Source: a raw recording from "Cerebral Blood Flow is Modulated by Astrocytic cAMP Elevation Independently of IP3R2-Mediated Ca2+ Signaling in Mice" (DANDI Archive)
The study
The authors ask whether raising cAMP in mouse cortical astrocytes changes blood vessel diameter, and whether this needs calcium release through IP3R2. They use bPAC, a bacterial enzyme that makes cAMP under blue light, delivered to astrocytes by AAV.

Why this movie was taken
It is one of a set of recordings of bPAC and control mice given a 25 ms blue-light pulse; this is a bPAC mouse (male, about 10 weeks, ketamine-xylazine anaesthesia). Somatosensory cortex is seen from above by one-photon macroscope. Albumin-mScarlet labels plasma, so vessels are bright; astrocytes and cAMP are not shown. Left: fluorescence. Right: smoothed change from the first 18 s, -5% (black) to +5% (white), grey none. Bright lines on both walls mean widening, dark lines narrowing; one of each means movement. Slow, even vessel brightening can come from background bleaching. The clip is a 0-119.2 s excerpt, 150 frames, 0.8 s apart, each averaging four raw frames. The pulse is expected near 19 s but is not stored or clearly visible. Sideways shifts were corrected and broad brightness changes divided out. Scale not recorded. It was not chosen for its content and may be uneventful.

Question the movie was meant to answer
Does the diameter of surface vessels change after the light pulse, and if so which vessels, in which direction and when?

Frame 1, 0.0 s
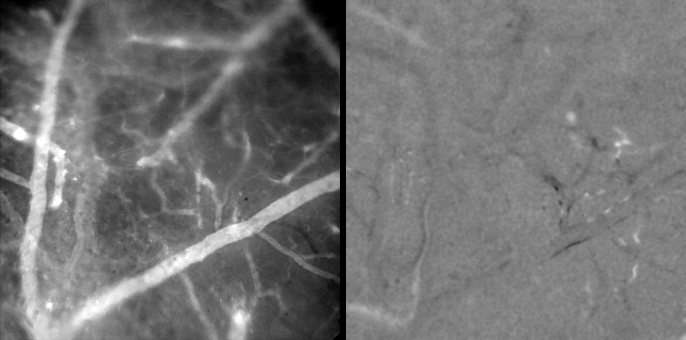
Surface vessels of the somatosensory cortex fill this field, their plasma lit by albumin-mScarlet. Two broad, smooth trunks converge and collect thin tributaries, so they are probably pial veins. A dimmer, winding vessel beside one trunk could be an arteriole or a small vein, since flow direction is not shown yet; a broader, fainter band, probably a second vessel, runs along its side away from that trunk. Arterioles are wrapped in contractile smooth muscle and normally set local blood supply, whereas veins have little muscle and change calibre mostly passively. Astrocyte endfeet cover vessels within the cortex and can release vasoactive signals or alter potassium and metabolites around the muscle. The experiment will make cAMP inside astrocytes with bPAC, to ask whether this changes vessel tone and whether IP3R2 calcium release is needed.

This is baseline, well before the expected pulse near 19 s. Most vessels match their 18 s average, and the large trunks show no paired wall lines. The winding vessel has a faint gain along one side with a weak loss along the other for part of its course, which could be a slight displacement or uneven streams of plasma and red cells; a small branch entering its lower end carries extra plasma signal. Small vessels near the other trunk carry patchy gains and losses, probably from uneven passage of red cells and plasma. The bed is therefore perfused and near rest, with small spontaneous fluctuations.

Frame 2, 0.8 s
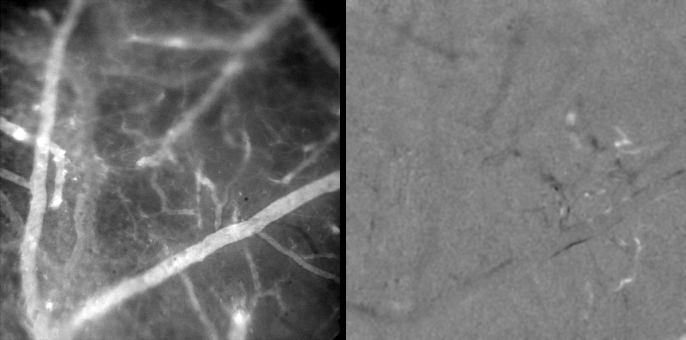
The pial bed is still at rest before the pulse, and the one clear change is that the winding vessel's gain-and-loss pair has faded to near background within 0.8 s. Smooth muscle usually takes about a second or longer to alter arteriolar calibre, so such a brief, lopsided signal is unlikely to be a change in tone. The trunks, whose sharp walls would reveal a shift of the cortex, hold the same position in both frames, so unevenly mixed plasma and red cells passing through the lumen explain it better than movement.

Blood composition in the small vessels still varies. Several patches beside the broad trunk persist, while a thin branch below it now carries extra plasma signal along a more continuous stretch, probably because a plasma-rich, red-cell-poor segment is passing through. The trunk keeps a dark streak along one wall near where small branches meet it, without a matching line opposite. This is probably a red-cell-rich stream hugging the wall, as happens where venous tributaries merge, rather than narrowing. No vessel shows a sustained diameter change.

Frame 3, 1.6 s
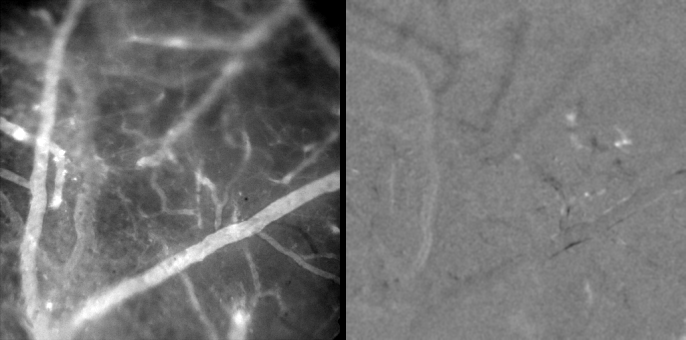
The winding vessel gains plasma signal across its lumen, well before the expected pulse. Much of its length brightens together within 0.8 s, as one broad band filling the lumen with no dark centre between two wall lines, so this does not show both walls moving outward. A plasma-rich, red-cell-poor stretch of blood passing through would do this; a slight passive stretch is harder to exclude, and smooth-muscle relaxation would normally be slower. Astrocyte cAMP driven by bPAC is not needed to explain it.

Several blurred branches elsewhere dim across their width, without paired wall lines. They may carry more red cells and less plasma at the same moment, so neighbouring vessels are changing in opposite directions and one frame cannot settle widening.

The broad trunks show no paired widening. The plasma-rich stretch in the thin branch below one trunk has largely faded, supporting a passing segment of blood.

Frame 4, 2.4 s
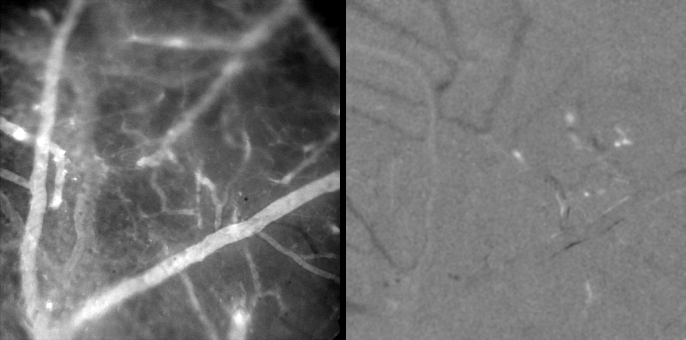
The winding vessel's plasma signal has returned towards its resting level, leaving a weak residue along its course. A gain that comes and goes within about 1.6 s is better explained by a plasma-rich stretch passing through than by smooth-muscle relaxation, so there is still no sign of widening.

Dimming now reaches more of the thin branches around this vessel, and one runs as a continuous dark line under or over the neighbouring trunk to meet its lower end. This branch joins the winding vessel, so they probably share blood. It could be slightly narrowed, with walls too close together to resolve, but it is more likely to be temporarily richer in red cells. Whether the branch feeds the winding vessel or is fed by it would help tell vein from arteriole, and this frame does not show the direction.

Near the second trunk, a thin branch has switched from loss to gain, fitting patchy blood flow. The trunks still show no paired wall change, and the pulse is over 16 s away.

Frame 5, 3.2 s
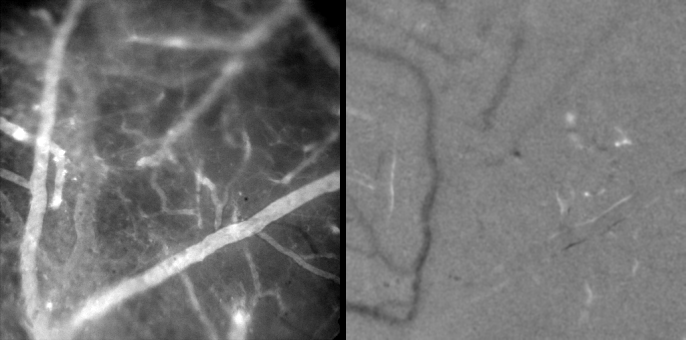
The winding vessel has abruptly lost plasma signal across its full width and along nearly its whole course, just after the branch that meets its lower end went dark at 2.4 s, while several other branches have recovered. A near-simultaneous loss over such a length within 0.8 s looks too fast for smooth-muscle constriction. Blood richer in red cells has probably filled the lumen, perhaps partly supplied by that branch, though one such event cannot fix the direction of flow. The loss fills the lumen instead of tracing two walls, so I would not call it narrowing. A pressure pulse would reach all connected branches almost together, yet they dim at different moments, which favours passing changes in blood composition.

The trunk beside it gains along one wall, with only a faint loss opposite, and the second trunk pairs gain on one wall with loss on the other in places. Neither trunk has moved enough to produce such lines, so streams of plasma and red cells from their tributaries, running side by side along the walls, explain them better than displacement.

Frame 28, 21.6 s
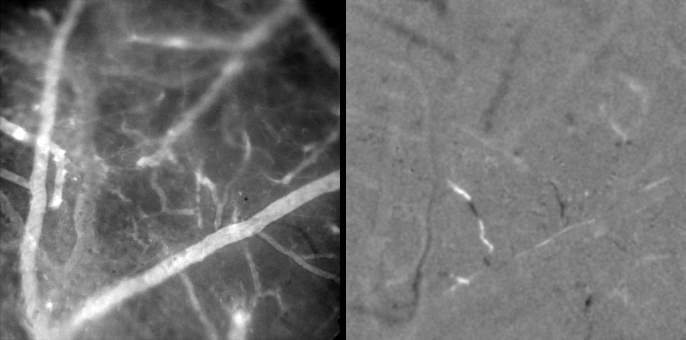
About 2.6 s after the expected pulse, no vessel shows a widening or narrowing that sets it apart from baseline, and the winding vessel has only a weak loss along its lower stretch. If bPAC is raising astrocyte cAMP, any vascular effect has not yet emerged.

The baseline has instead revealed how blood drains here. Several times before 19 s, as at 4.0-6.4 s and 12.8-14.4 s, a plasma-rich stretch lit an upper branch, then the connecting branch beside the winding vessel, then a side branch leading away, taking about 1.6-2.4 s. Such ordered travel means the changing signal is mostly blood composition carried by flow, not vessel tone. Near the second trunk, a frozen pattern of bright and dark microvessels switched abruptly at 4.8 s, so capillary flow there also stops and starts spontaneously.

A thin, probably capillary, vessel between the winding vessel and the second trunk now carries bright plasma segments separated by dark gaps, probably red-cell clusters. From 19.2 to 21.6 s they advance toward the winding vessel and the fainter band beside it. This gappy flow began by 18.4 s, before the expected pulse, so it is probably spontaneous. Flow toward these vessels suits a draining venule better than an arteriole.

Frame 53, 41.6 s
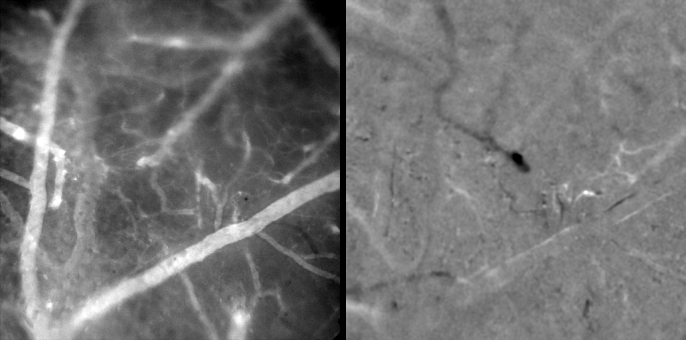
About 22 s after the expected pulse, the surface vessels still show no sustained change in calibre. The winding vessel swings from gain to loss within a second or two, across its lumen, as it did before the pulse. At 40.8 s a spot beside the central vessel's blunt end turns dark, and by 41.6 s the darkness has spread along the thin branch that leads from it toward the winding vessel. Red-cell-rich blood is therefore probably rising from the cortex at this spot and flowing along the surface, which would make it an ascending venule seen end-on rather than an arteriole turning down. Plasma-rich blood from the upper branch took the same exit route at 22.4-24.0 s, so two inflows converge here, as in venous drainage. The spot was bright at 40.0 s, and so fast a reversal fits changing red-cell content better than cAMP-driven constriction.

Capillary flow has been redistributed more lastingly. The gappy plasma segments have mostly gone, while a branched microvessel network near the second trunk has been plasma-rich since about 30 s, and small neighbouring branches stay dimmer, probably carrying more red cells. The trunks' one-sided wall lines fit uneven blood streams. A causal link to the pulse is unproven.

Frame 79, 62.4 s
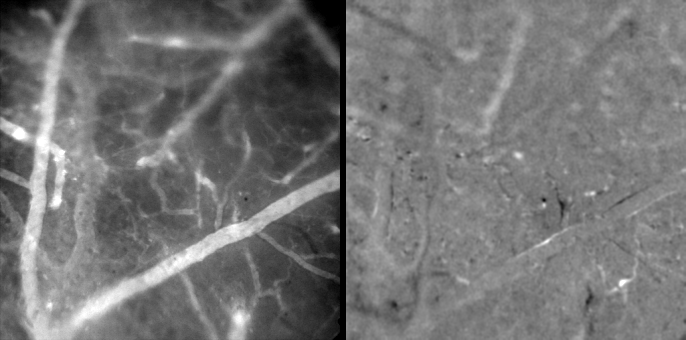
About 43 s after the expected pulse, the surface vessels still carry passing changes in blood composition around much the same calibre. At 59.2 s plasma-rich blood fills the upper branch and the connecting branch, by 60.0 s it has reached the curved stretch beyond, and by 60.8 s it lies in the side branch leading away. At 60.8 s the spot by the central vessel's blunt end turns dark, and at 61.6 s the connecting branch darkens in turn. This repeats the order seen by 41.6 s: the spot and the upper branch both empty into one vessel, supporting venous drainage. Neither a heartbeat pressure pulse, which would cross all branches almost at once, nor a focus shift would produce this sequence.

The winding vessel's lower continuation near the trunks' junction stays dim. It shows no paired dark wall lines, so a higher red-cell content or slow background change is more likely than constriction.

Capillary flow has been rerouted again: the network that was plasma-rich at 41.6 s has faded, while another across the second trunk stays plasma-rich for at least 3 s. The trunks keep one-sided wall changes, fitting uneven streams and perhaps a very slight drift. No clear cAMP-driven diameter response has emerged.

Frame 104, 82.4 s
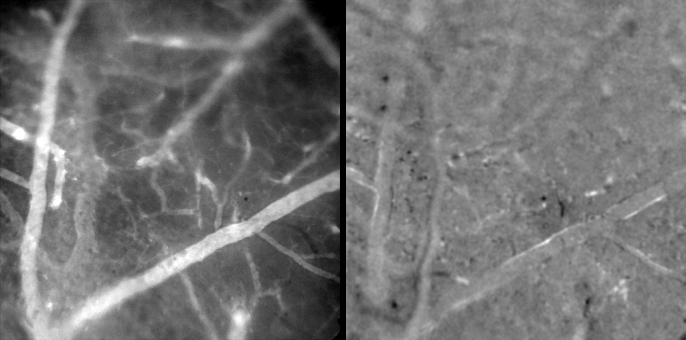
About 63 s after the expected pulse, the surface vessels are still fluctuating around their earlier calibre. The winding vessel gains plasma signal along nearly its whole course at 80.0 s, then loses most of that gain by 81.6 s, including in the lower continuation I flagged at 62.4 s. Faint gain now flanks a darker centre in its lower stretch, but this is not good evidence of widening. One of the two lines lies outside the fluctuating lumen, on the fainter vessel alongside, which has been brightening slowly in step with the trunks; the dark centre appears whenever red-cell-rich blood dims the lumen, and did so before the pulse.

At 80.8 s the spot near the central vessel's blunt end and the branch leading from it are dark again, so red-cell-rich blood is probably leaving the ascending venule. The connecting branch meets the winding vessel in this view, yet their signals have varied independently, so it probably crosses or runs beside it instead of mixing with it.

The first trunk and several tributaries have brightened steadily, probably because background bleaching makes vessels look relatively brighter. The plasma-rich network across the second trunk has mostly faded, so capillary flow remains variable. No clear cAMP-driven diameter response is visible.

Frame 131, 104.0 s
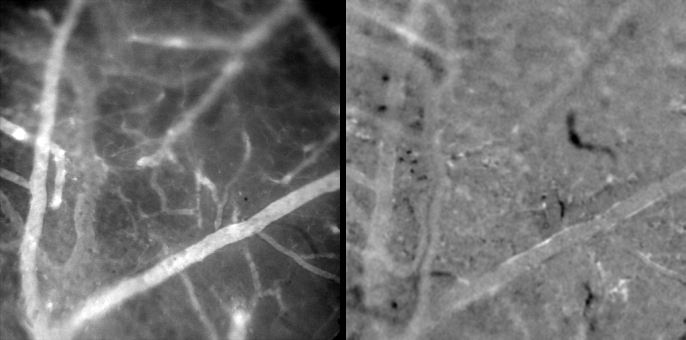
A small curved microvessel between the central vessel and the second trunk has probably stalled. A plasma-rich segment entered its end nearer the second trunk at 83.2 s and moved through, with a dark column close behind that filled the vessel by 87.2 s and has not moved since. The darkness advanced with the blood, so the lumen is probably packed with red cells, perhaps behind a plug, though later narrowing or collapse is possible. Flow had been changing spontaneously in this group of microvessels before the pulse, so cAMP is not needed. Another microvessel across that trunk has also darkened further.

The winding vessel again shows faint gain on either side of a darker centre from 101.6 to 104.0 s, but this does not establish widening. The line on one side still belongs to the fainter vessel alongside, which brightens steadily with the trunks, probably through background bleaching, and the centre darkens only when red-cell-rich blood fills the lumen. The lumen that carries these fluctuations is no wider than earlier, to within about a tenth, and may have shifted very slightly toward the first trunk. Plasma-rich stretches still pass from the upper branch to the side branch in the same order as before. The trunks show no paired widening, so no cAMP-driven dilation is established.

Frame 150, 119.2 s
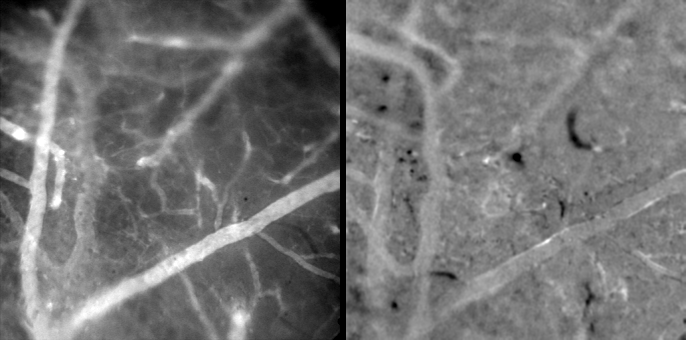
The winding vessel shows no convincing change in calibre about 100 s after the expected pulse. Faint gain flanks a darker centre in its lower stretch from 116.0 to 117.6 s, as at 104.0 s, but one of these lines is still the fainter vessel alongside; plasma-rich blood then fills the lumen at 118.4 s and the dark centre disappears. The same 118.4 s frame shows plasma-rich blood in the upper and connecting branches, and by 119.2 s it has moved on into the side branch, repeating the earlier drainage order. The spot beside the central vessel's blunt end also flips from bright to dark in 0.8 s, probably as blood of different red-cell content rises through an ascending venule.

The dark curved microvessel, fixed for about 30 s, recovers plasma signal in its tail at 118.4 s, and a small bright segment follows at 119.2 s while the rest stays dark. This favours a column of packed red cells beginning to move over collapse. A small capillary loop nearby has meanwhile stayed plasma-rich since about 105 s.

The trunks show no paired widening. The slow gain shared by the trunks and the fainter companion fits background bleaching, so a cAMP-driven response in this field is not shown, although a small change in the winding vessel could be missed.

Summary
Arterioles set local cortical blood supply through smooth muscle; capillaries exchange with tissue, and veins drain it with little active tone. Here bPAC should raise cAMP in astrocytes, whose endfeet can influence arteriolar muscle. The movie shows only the plasma side. From the start, the winding vessel swung between gain and loss (loss at 3.2 s), across its whole lumen. These swings are mostly blood composition: plasma-rich or red-cell-rich stretches repeatedly travelled from a spot and an upper branch, through a connecting branch, into one side branch within 1.6-2.4 s. Two lower branches likewise lead the winding vessel. Converging flow suggests venules, although arterial anastomoses are not excluded. No sustained calibre change is established after the expected 19 s pulse.

Capillary flow changed more clearly. Plasma segments separated by dark gaps moved from 18.4 s into 21.6 s, and plasma-rich networks shifted at 41.6 and 62.4 s. The curved microvessel filled with a dark column from 84 to 87 s and began to clear only at 118.4 s.

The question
This movie answers only partly. It argues against a large diameter change in the vessels that could be followed. The winding vessel's fluctuating lumen kept its width to within about a tenth, with no consistent trend. The first trunk stayed within about 1%; one stretch of the second, with a one-sided wall gain, read about 2.5% wider, while another stretch did not. The paired lines at 82.4, 101.6-104.0 and 116.0-117.6 s are not wall movement: one belongs to a fainter vessel alongside that brightens with the trunks, and similar patterns appear before the pulse whenever the lumen dims. Control mice show the same slow vessel brightening, fitting bleaching. No vessel shows convincing narrowing. No vessel is securely identified as an arteriole, so the most likely target of astrocyte cAMP is poorly tested; the pulse is not visible, cAMP is not measured, and one bPAC recording cannot link any change to bPAC.

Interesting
1. The curved microvessel probably stalled. A plasma segment swept through from 83.2 s, a dark column followed and stayed fixed for about 30 s, then its tail cleared. In other mouse cortex most individual stalls lasted under 8 s [PMC10495839], so this one is long. Packed red cells or a white-cell plug are possible. I am fairly confident of a stall, but not of its cause: abrupt switches near 5 s preceded the pulse. Two-photon line scans with labelled leukocytes, in bPAC and control mice, would test this.

2. A spot beside the central vessel's blunt end switches within 0.8 s, and its dark phases then pass along the branch leading away. It is probably an ascending venule. My confidence is moderate; depth stacks and faster imaging would confirm flow direction, and an arterial label would settle vessel identity.

3. Fixed round spots near the first trunk are bright at the start and fade steadily, by about 3% at the end. A control recording has many more, so bleaching is likely and bPAC is not needed. They may be autofluorescent or tracer-loaded perivascular cells; macrophage labelling would test this.

